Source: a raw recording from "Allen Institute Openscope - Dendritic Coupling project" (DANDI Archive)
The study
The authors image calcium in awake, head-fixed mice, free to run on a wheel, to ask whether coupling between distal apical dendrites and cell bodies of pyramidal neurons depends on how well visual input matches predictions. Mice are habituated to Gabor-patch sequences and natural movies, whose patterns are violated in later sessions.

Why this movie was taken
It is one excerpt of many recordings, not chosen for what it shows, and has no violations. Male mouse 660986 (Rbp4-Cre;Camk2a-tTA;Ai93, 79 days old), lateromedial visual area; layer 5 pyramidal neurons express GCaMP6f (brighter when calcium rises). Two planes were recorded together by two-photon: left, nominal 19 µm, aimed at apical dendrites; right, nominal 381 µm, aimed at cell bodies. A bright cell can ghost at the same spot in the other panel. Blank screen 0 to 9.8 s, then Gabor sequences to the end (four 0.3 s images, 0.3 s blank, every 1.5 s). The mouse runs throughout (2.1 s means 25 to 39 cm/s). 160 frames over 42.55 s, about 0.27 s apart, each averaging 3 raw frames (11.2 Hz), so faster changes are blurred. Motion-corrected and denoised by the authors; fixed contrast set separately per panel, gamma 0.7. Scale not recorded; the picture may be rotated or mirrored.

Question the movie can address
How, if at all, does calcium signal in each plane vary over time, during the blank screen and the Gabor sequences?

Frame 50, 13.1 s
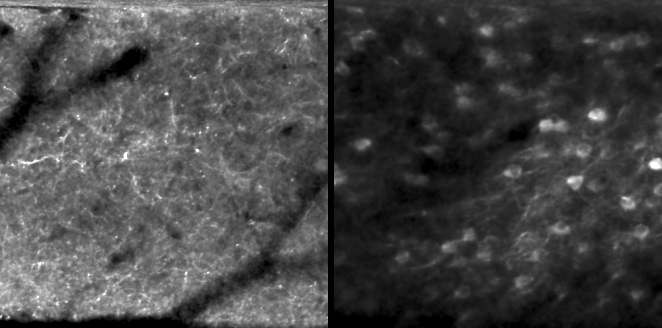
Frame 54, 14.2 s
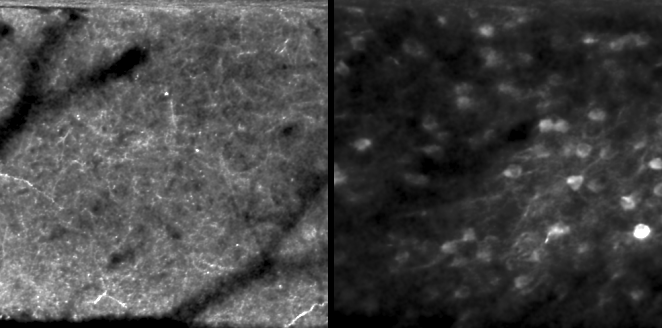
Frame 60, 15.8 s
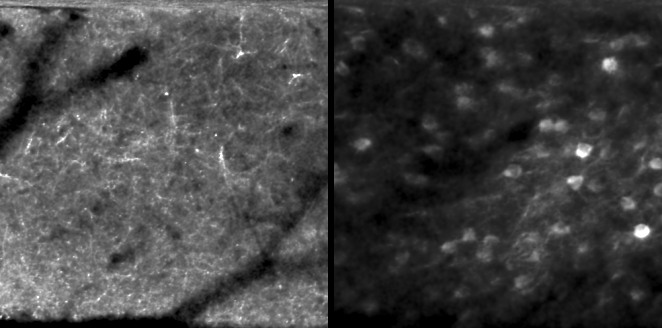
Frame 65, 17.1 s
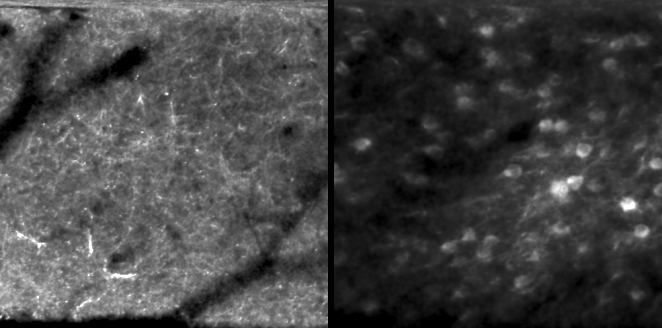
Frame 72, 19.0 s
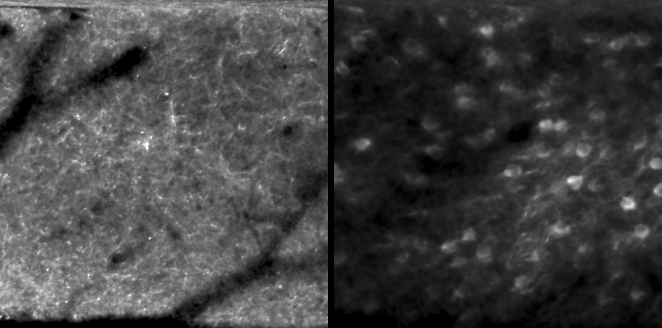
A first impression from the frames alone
A short deep process fires only 0.2 to 0.5 s after sequence onset, in 7 of 22 sequences. The notes record seven starts (sequences 3, 5, 6, 7, 14, 15 and 16), all in the same early window and none in the 9.8 s blank. They fall in two runs separated by a long silent gap. Inference: a dendrite or cell driven by the first image, or by the end of the inter-sequence blank, whose gain switches on and off over several seconds. The clustering into runs is not explained by stimulus timing alone.

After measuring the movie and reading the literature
Deep process answers 7 of 22 image sequences
One small neuronal process deep in a mouse's visual cortex lit up early in 7 of 22 repeating image sequences and never on the preceding blank screen, but it is not established that its responsiveness switched on and off, and the slow glow between its responses comes largely from the image denoising.

What cannot be tested comes first. This excerpt holds 22 sequences and one process. Its orientations, pupil, gaze, undenoised trace and the rest of the session were not supplied, so why a given sequence succeeds or fails is unknown.

What is seen: a short process in the upper-left of the deep plane, against a dim cell body, brightens in 7 of 22 sequences (3, 5, 6, 7, 14, 15, 16), 7 of 7 times early, and 0 times in the 9.8 s blank. Responses (52 to 120 units) and failures (-10 to +14) do not overlap; a smaller unsubtracted box keeps the gap but shows possible weak rises in sequences 1, 12 and 21. Locking beats uniform timing at p=2.5e-5, or about 3e-4 corrected for 12 testable deep sites. It is unlikely to be a superficial ghost, although the superficial signal did rise in sequences 3 and 7. Whether the process belongs to the adjacent soma is open.

Locking is ordinary in this movie: 4 of 12 deep sites with enough events lock tightly, against 0.6 expected. An early population bias appears in 2 of 4 other Gabor movies, is not found in the other 2, and is absent from the natural-movie control. Sub-frame fitting puts onset near 0.41 s if labels mark bin starts, favouring the second image; bin centres would favour the first. This is undecided.

The switching of gain is not supported. Three runs among seven responses is marginal (p=0.054, chosen after the fact), the long gap is unremarkable (p=0.39), and sequence 4 fails inside the first group. None of 8 other locked sites is significantly clustered, with low power. Running does not differ, at 2.1 s resolution.

Processing matters here. The trace sits on a slow raised baseline that resembles a state. Isolated events in 5 of 5 denoised movies carry a pedestal with edges near 2.7 s before and after; the single undenoised movie shows no clear edges. At this site the best window is also 2.7 s, 30 raw frames, though it explains 68% of the variance. The baseline is therefore mostly denoising (inference). Denoising could also favour the visibility of events near others, and so exaggerate runs; untested. Averaging three raw frames limits timing but cannot create locking to a 1.5 s cycle, which is not a whole number of frames. The short excerpt limits the clustering test.

Sister-dataset orientation is redrawn per sequence, and cortical responses to brief images often fail; these suffice. The nearest paper, PMC10192216, already describes sequence-onset responses. What is left is one more example.

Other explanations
1. Gain switching over seconds: about 10%. For: 7 responses in 3 runs. Against: p about 0.05 on a pattern picked after the fact; failure in sequence 4; running the same (32.9 vs 32.3 cm/s, p=0.72; only 2.1 s means). Population onsets were slightly more numerous in the seven (deep 4.4 vs 3.5, superficial 11.3 vs 10.4), untested for significance. Missing test: full-session raster with pupil.
2. Sequence-specific stimulus (mean orientation or patch jitter): about 35%, inside the favoured family. For: the sister design redraws mean orientation from four values, and 7 of 22 is near one in four. Against: response maps are not more alike within the seven (deep p=0.67, superficial p=0.59). A positive control detects 10 added sites (p about 0.02) but not 3 (p about 0.2), so only a broad shared response is excluded. Overlap of this set with the other 8 locked sites is no more than chance for any (lowest p=0.08).
3. Chance alignment of spontaneous events: under 2%, by the p values above.
4. Superficial crosstalk: under 5%. Superficial rises of 28 and 60 in sequences 3 and 7 speak for some shared signal; changes of 1 to 13 in the other five speak against it as the source.
5. Signal belongs to the adjacent soma: open. The soma rises in all seven (25 to 67) but also up to 31 in others, such as sequence 9. Spread cannot be separated from co-activity.
6. Motion, repeats, saturation: under 2%.

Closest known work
Nearest: PMC10192216 (opened in passages), the sister OpenScope dataset with near-identical A-B-C-D-G Gabor sequences. Same: text says somatic and dendritic ROIs respond clearly, many to stimulus onset; the Fig. 5a caption describes traces to every consistent sequence for example ROIs, so it likely shows trial-to-trial variation. Differs: different mice and sessions; no run or gain-state analysis in the passages read. Left as new: only this one process in LM, and a marginal clustering.
PMC10860604 (opened in passages): same design; mean orientation varies by sequence and eyes move freely. Differs: population and violation responses.
PMC7132908 (opened in passages): mouse V1 neurons fail on about 85% of trials on average at preferred orientation for brief stimuli. Same: unreliable responses. Differs: spikes, V1, no runs.
PMC6974354 (opened in passages): V1 layer 5 soma and tuft calcium; visual stimulation and locomotion raise activity without altering coupling. Differs: no sequence locking.
PMC12552699 (opened in passages): blind-spot denoisers rebuild the central frame from adjacent frames; cites DeepInterpolation. The DeepInterpolation paper (PMC8833814) could not be opened; that it was used here, with a 30-frame window, is recalled, not read.
PMC9481246, PMC11499870 (abstracts only): behaviour-related variability and slow drift of visual responses.

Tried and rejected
Lower-right processes near (283,243) and (283,272) were first suspected; they did not match the seven sequences. Running as a gate: no difference. Shared stimulus identity through map similarity: no effect; positive control shows it needs about 10 shared sites. Shared response sets with 8 other locked sites: none beyond chance. Same process 2 days earlier: planes align with about a 15 px shift, but the nearest bright site had one large event. Sham periods of 1.1 to 1.9 s: main-movie R 0.05 to 0.08 deep, 0.07 to 0.23 superficial, against 0.19 and 0.25 at 1.5 s, so the superficial contrast is modest. First script failed on a missing module.

